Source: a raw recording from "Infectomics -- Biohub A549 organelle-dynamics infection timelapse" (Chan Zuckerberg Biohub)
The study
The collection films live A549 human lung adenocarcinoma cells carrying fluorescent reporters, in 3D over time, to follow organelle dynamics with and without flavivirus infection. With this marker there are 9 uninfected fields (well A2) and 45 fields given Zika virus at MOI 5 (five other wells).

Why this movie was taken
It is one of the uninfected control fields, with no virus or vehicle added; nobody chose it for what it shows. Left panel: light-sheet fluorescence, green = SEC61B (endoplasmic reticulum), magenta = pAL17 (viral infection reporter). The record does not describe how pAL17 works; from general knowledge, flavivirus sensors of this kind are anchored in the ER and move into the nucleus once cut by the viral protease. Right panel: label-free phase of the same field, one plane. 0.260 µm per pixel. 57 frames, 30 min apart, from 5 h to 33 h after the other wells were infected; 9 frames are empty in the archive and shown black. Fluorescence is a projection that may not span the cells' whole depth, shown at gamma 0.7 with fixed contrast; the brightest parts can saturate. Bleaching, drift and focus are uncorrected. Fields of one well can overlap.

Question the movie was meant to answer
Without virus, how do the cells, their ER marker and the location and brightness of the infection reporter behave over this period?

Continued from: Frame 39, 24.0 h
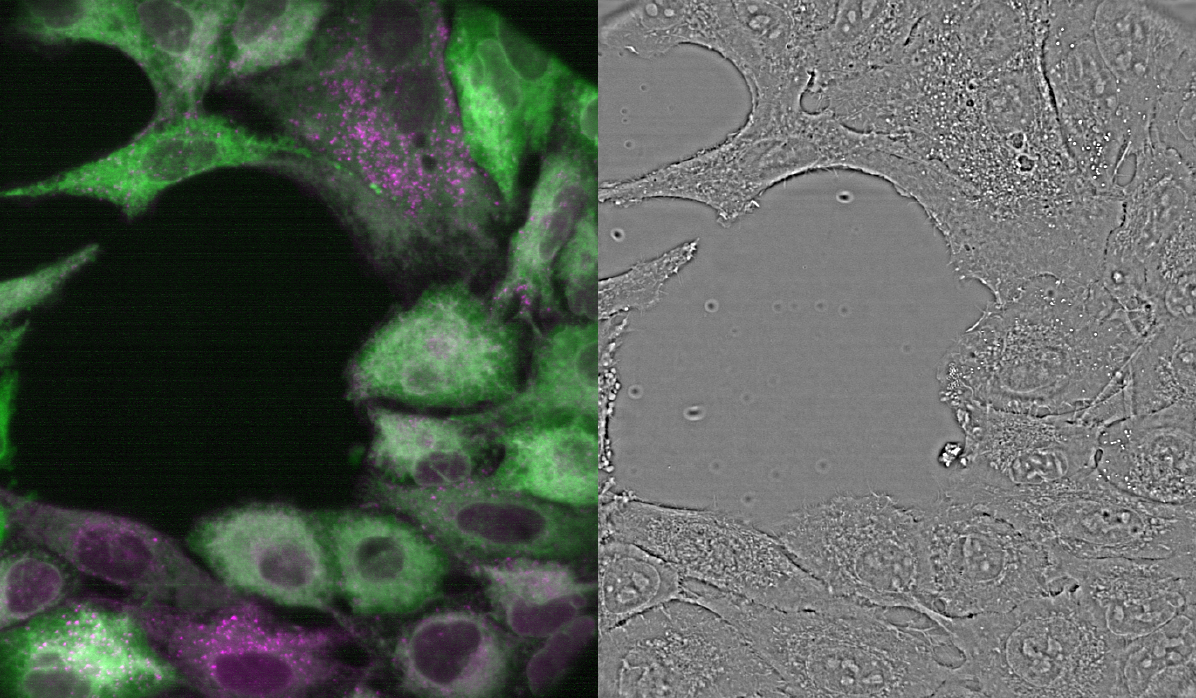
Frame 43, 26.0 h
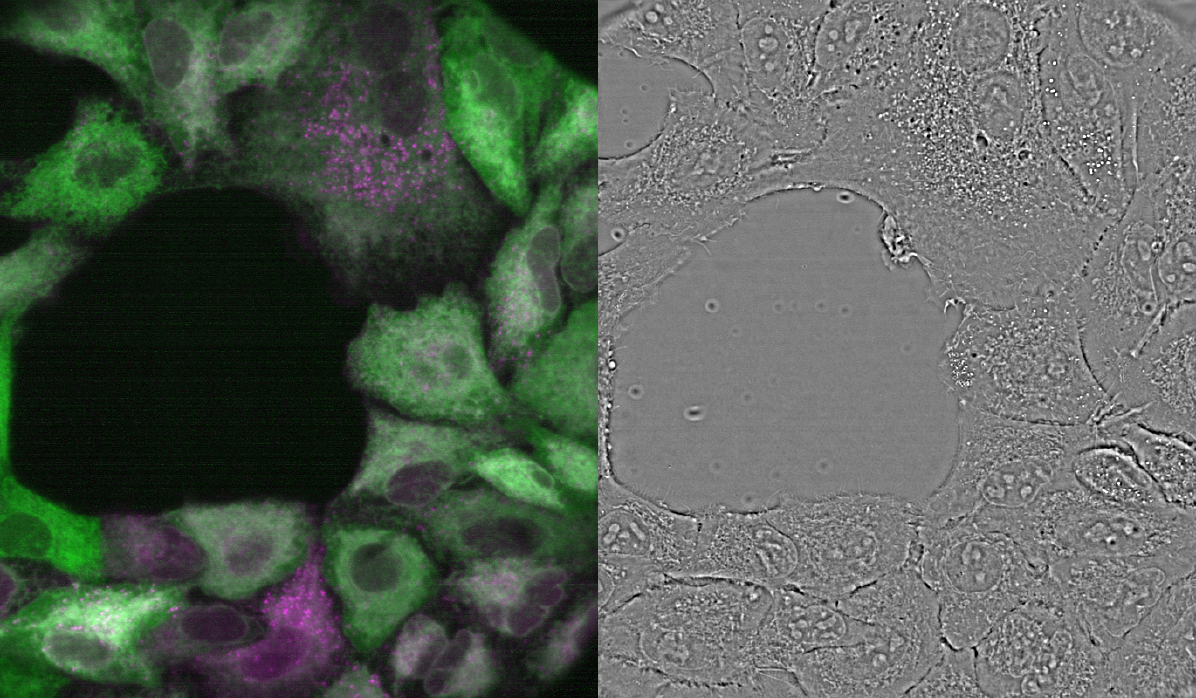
Three cells have divided in two hours, the busiest spell so far. At lower left, a spread pAL17-bearing cell rounded to a teardrop by 24.5 h and was two bodies by 25.0 h. At the right edge, a SEC61B-rich cell was spherical at 24.5 h, blebbed as it split at 25.0 h, probably through cortical contraction, and its visible daughter was flattening by 26.0 h. At lower right, a cell lost its nuclear rim by 25.0 h and became two small daughters by 25.5 h. Daughter nuclei carry pAL17 without an obvious gain over baseline.

The recent daughter beside the gap changed from a lobed nucleus to a smooth oval by 25.5 h, which supports envelope folding rather than two nuclei.

The docked cell's arm thinned to a strand at 25.0 h, then the cell became compact, probably by actomyosin retraction, while an ER-poor lamella spanned the space. Below, the pAL17-rich puncta-bearing cell wedged between two neighbours toward the gap, whose smooth edges suggest tension along the bordering cells.

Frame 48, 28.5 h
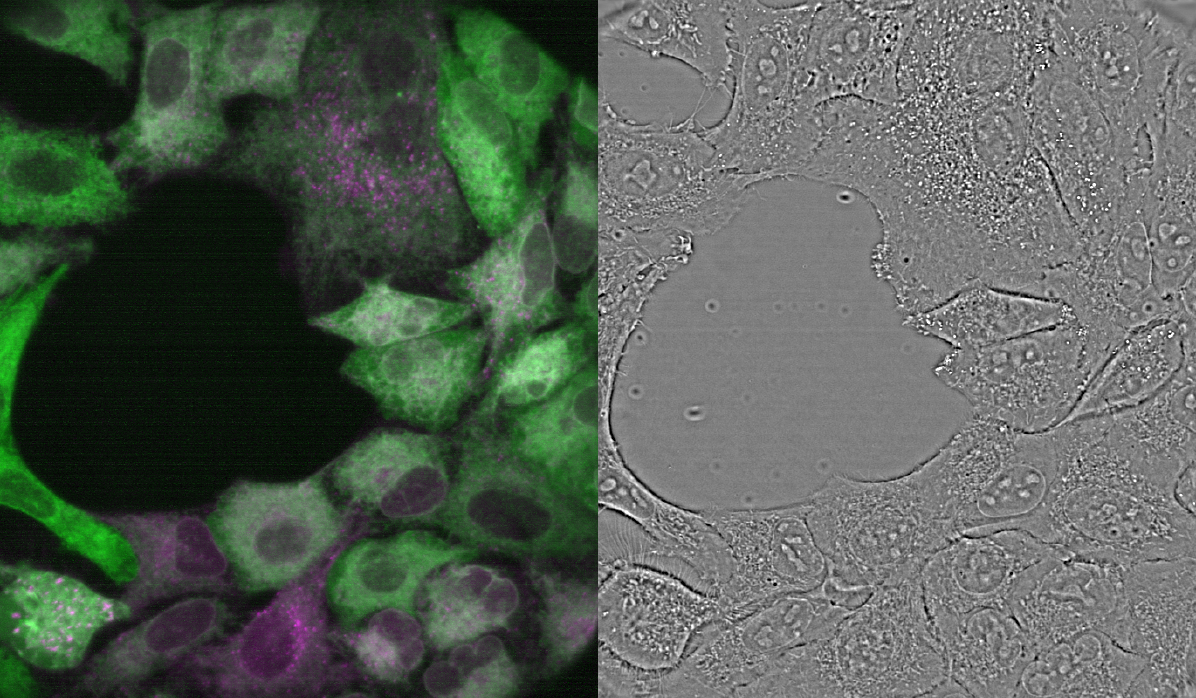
The SEC61B-rich cell at the gap's right edge has divided quickly. It was spread with a visible nucleus at 26.0 h, spherical and tethered by retraction fibres at 26.5 h, and split into two daughters by 27.0 h. Rounding briefly uncovered substrate beside it, and a neighbour's puncta-bearing tail reached into the space. The daughters, still pressed together, show SEC61B-rimmed nuclei by 27.5 h; the lower one spreads, while the upper stays narrow and pointed, perhaps still under tension.

A SEC61B-rich cell at the upper-right edge probably divided as well. By 27.0 h its large nucleus had lost its rim and phase showed condensed, chromosome-like strands; by 28.0 h a smaller nucleus lay there, with any sister beyond the imaged edge.

At lower left, the puncta-bearing SEC61B-rich cell has probably entered mitosis. At 28.0 h it had a clear nucleus with a small second body, perhaps a micronucleus; by 28.5 h it is compact, without a nuclear outline, its puncta scattered throughout.

The pAL17-rich wedge cell drew most of its body back toward its nucleus, leaving a thin arm between spreading neighbours. Several lower-right nuclei remain lobed hours after the nearby divisions, possibly from incomplete envelope smoothing or uneven segregation. No nucleus clearly gains pAL17.

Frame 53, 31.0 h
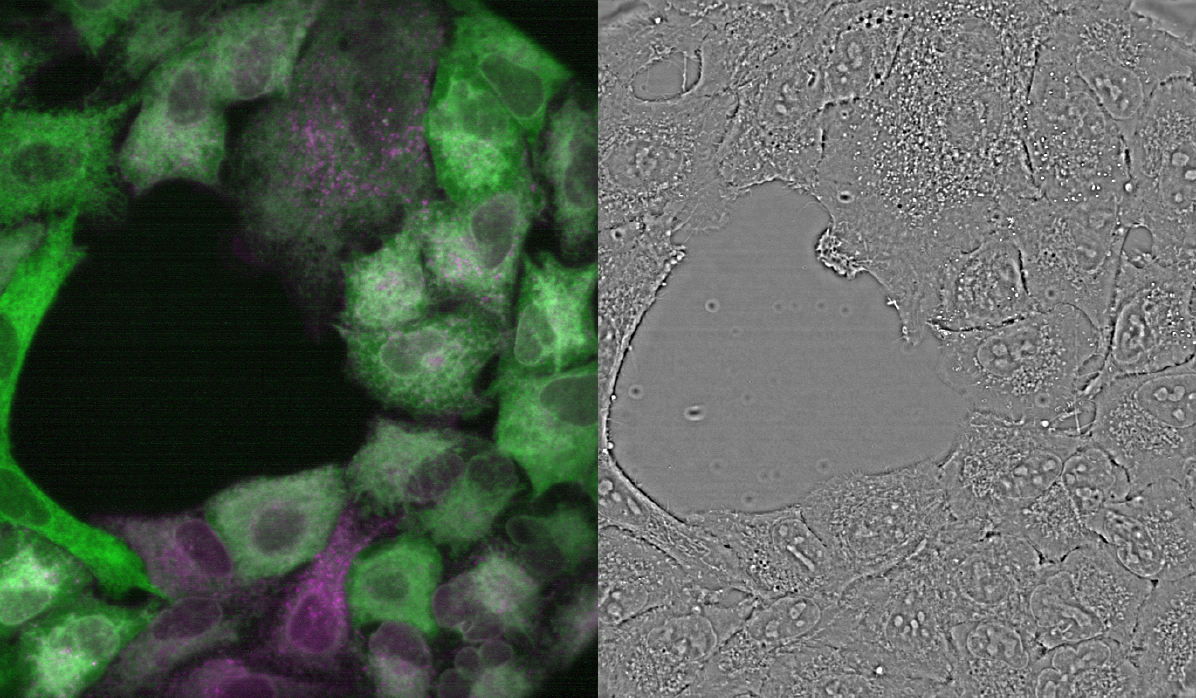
Three more cells have divided, each keeping a different amount of its spread shape. The puncta-bearing cell at lower left was in mitosis: two bodies appear by 29.0 h and flatten with SEC61B-rimmed nuclei by 31.0 h. The pAL17-rich wedge cell was round, tethered by retraction fibres, at 29.0 h and two daughters by 29.5 h, so its earlier withdrawal was probably premitotic. By 30.0 h one daughter had sent an arm back toward the gap, perhaps guided by its mother's retraction fibres.

The dim cell at lower right instead stayed angular. At 29.5 h its nuclear rim had given way to an ER-free centre, probably the spindle region, which excludes ER; two daughters followed by 30.0 h, with rimmed nuclei by 30.5 h. As it contracted, its neighbour stretched and that cell's nucleus narrowed, then recovered.

The ER-poor lamella advanced along the gap's upper right and bunched into ruffles by 31.0 h, while the small upper-left opening shrank. No daughter nucleus clearly gains pAL17 over its mother's baseline.

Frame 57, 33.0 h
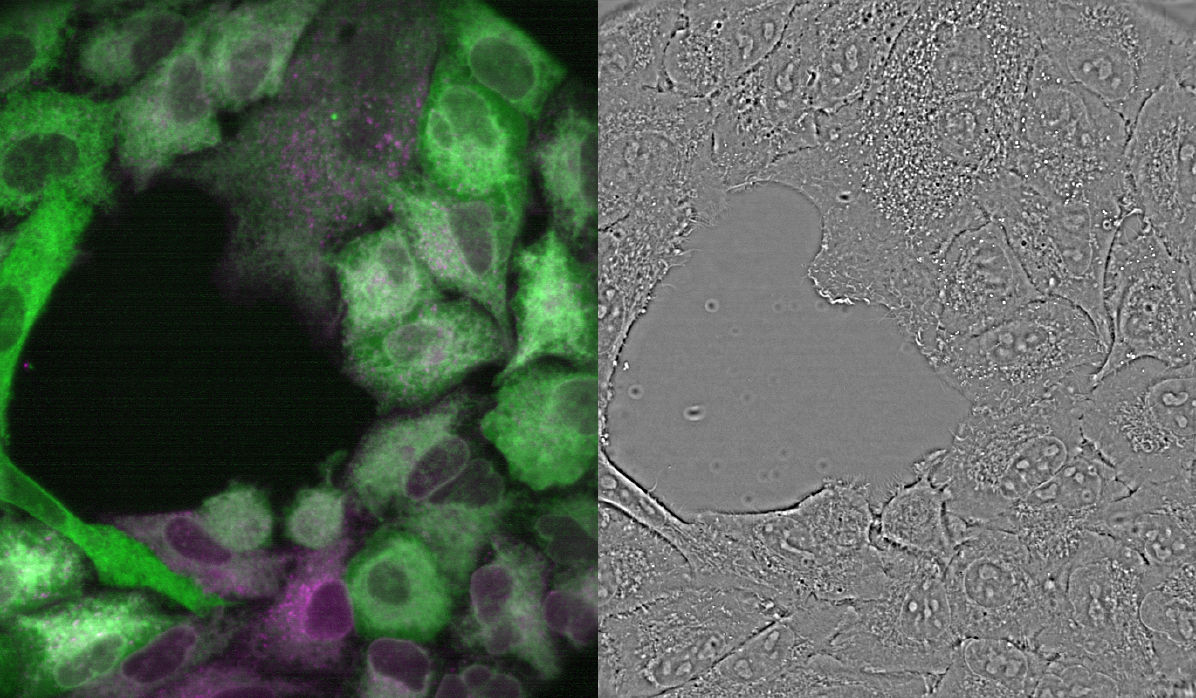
The cell on the gap's lower edge divides as the movie ends. It is itself a daughter of the large pAL17-rich cell, born by 13.0 h, so about 20 h separates the two divisions, close to the 21-hour mean reported for A549 cells (PMC4964947); its sister has not divided. It stayed spread, with a clear nucleus, until 32.0 h. By 32.5 h it had contracted to a bright-edged lens around a small ER-free centre, probably the spindle and chromosomes, and by 33.0 h it was two round daughters with no clear nuclear outlines yet.

At lower left, the SEC61B-rich cell shot a thin tip about 18 µm between its pAL17-bearing neighbours by 31.5 h; the tip then held its place while ER-filled cytoplasm thickened it. Cells closed the small upper-left opening by 32.0 h, but the main gap lost only about 3% of its area.

The recent pAL17-rich daughter's nucleus looks clearer, yet its reporter fell by about a fifth: ER signal over the nucleus fell too, probably as overlying cytoplasm cleared. Other nuclei show no clear gain. Over 28 h without virus, growth, crowding and division reshaped cells and ER, while nuclear pAL17 followed each cell's own expression and tended to fade.

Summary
These uninfected A549 cells fill space by moving, spreading and dividing, and their ER is reshaped at each step. At 5.0 h they were sparse; by 11.0 h they had linked into chains with smooth, concave free edges, probably under actomyosin tension. Contacts formed and broke repeatedly, and one blebbing cell crossed open substrate (about 20.0 h), then docked with the upper group.

About fifteen divisions are visible, some inferred from paired daughters or a lost nuclear rim. Three were clear by 13.0 h (at about 6.0, 12.0 and 13.0 h); most came after 22 h, when more cells were in view. At mitosis the SEC61B-outlined nuclear rim disappeared, ER was excluded from the cell centre in several mothers, and rimmed daughter nuclei usually returned within about an hour. One daughter born by 13.0 h was the last mother, splitting at 33.0 h: a 20-hour cycle, close to the 21 h reported for A549 (PMC4964947).

The open gap shrank from about 15,000 µm² at 5.0 h to 4,900 at 26.0 h, when cells surrounded it, and 4,000 at 33.0 h. Interphase ER kept its dense perinuclear zone and peripheral mesh throughout.

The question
The movie answers this partly. Without virus, SEC61B varied in brightness between cells and reorganised with shape and mitosis, with no lasting ER collapse visible. pAL17 appeared as cytoplasmic haze, puncta and nuclear signal, present in pAL17-rich nuclei from 5.0 h. No nucleus showed a clear sustained rise; several faded. The large pAL17-rich cell's nucleus lost about a third of its signal from 5.0 to 12.0 h, and the dim lower-right cell's more than half from 15.5 to 28.5 h, both before dividing. A second control field also faded overall, so bleaching is likely, with dilution possible.

Nuclear signal alone cannot indicate infection, but its ratio to cytoplasm may. Measured interphase nuclei here usually stayed dimmer than their cytoplasm, apart from nuclei just reforming after division. In one Zika-infected field, sampled nuclei were about 1.6 to 4 times brighter than cytoplasm by 15.5 h, and ER clumped beside many nuclei. Projection, focus, missing frames and cell turnover limit measurement, and a few nuclei set no threshold.

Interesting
1. The large puncta-rich upper cell appears to contain two nuclei from about 22.5 h. Its pAL17 puncta lost about half their contrast from 20.0 to 33.0 h without clearly changing in number, while the bright phase granules around them were abundant from 20.0 h and changed little. Bleaching is the simplest reading; reporter degradation in lysosome-like granules is possible. Confidence is moderate for binucleation, low for the granules' identity. Membrane and lysosome dyes, with bleaching controls, would test this.

2. Mothers differed in rounding: the one that split by 6.0 h stayed elongated, those of 12.5 and 32.5 h became lenses, and those at 11.5, 22.0, 26.5 and 29.0 h rounded fully. Adhesion or crowding may set how far they round. Confidence is moderate that shapes differed, low on cause, because 30-minute sampling can miss brief rounding. Imaging every 2–3 minutes on patterned substrates would help.

3. Several nuclei stayed lobed or indented for hours after nearby divisions, while two recent daughters' nuclei became smooth, one by 17.5 h and one by 25.5 h. This could reflect slow envelope smoothing or missegregation. Confidence is high for the shapes, low for cause. Lamin and histone labels with lineage tracking would distinguish them.

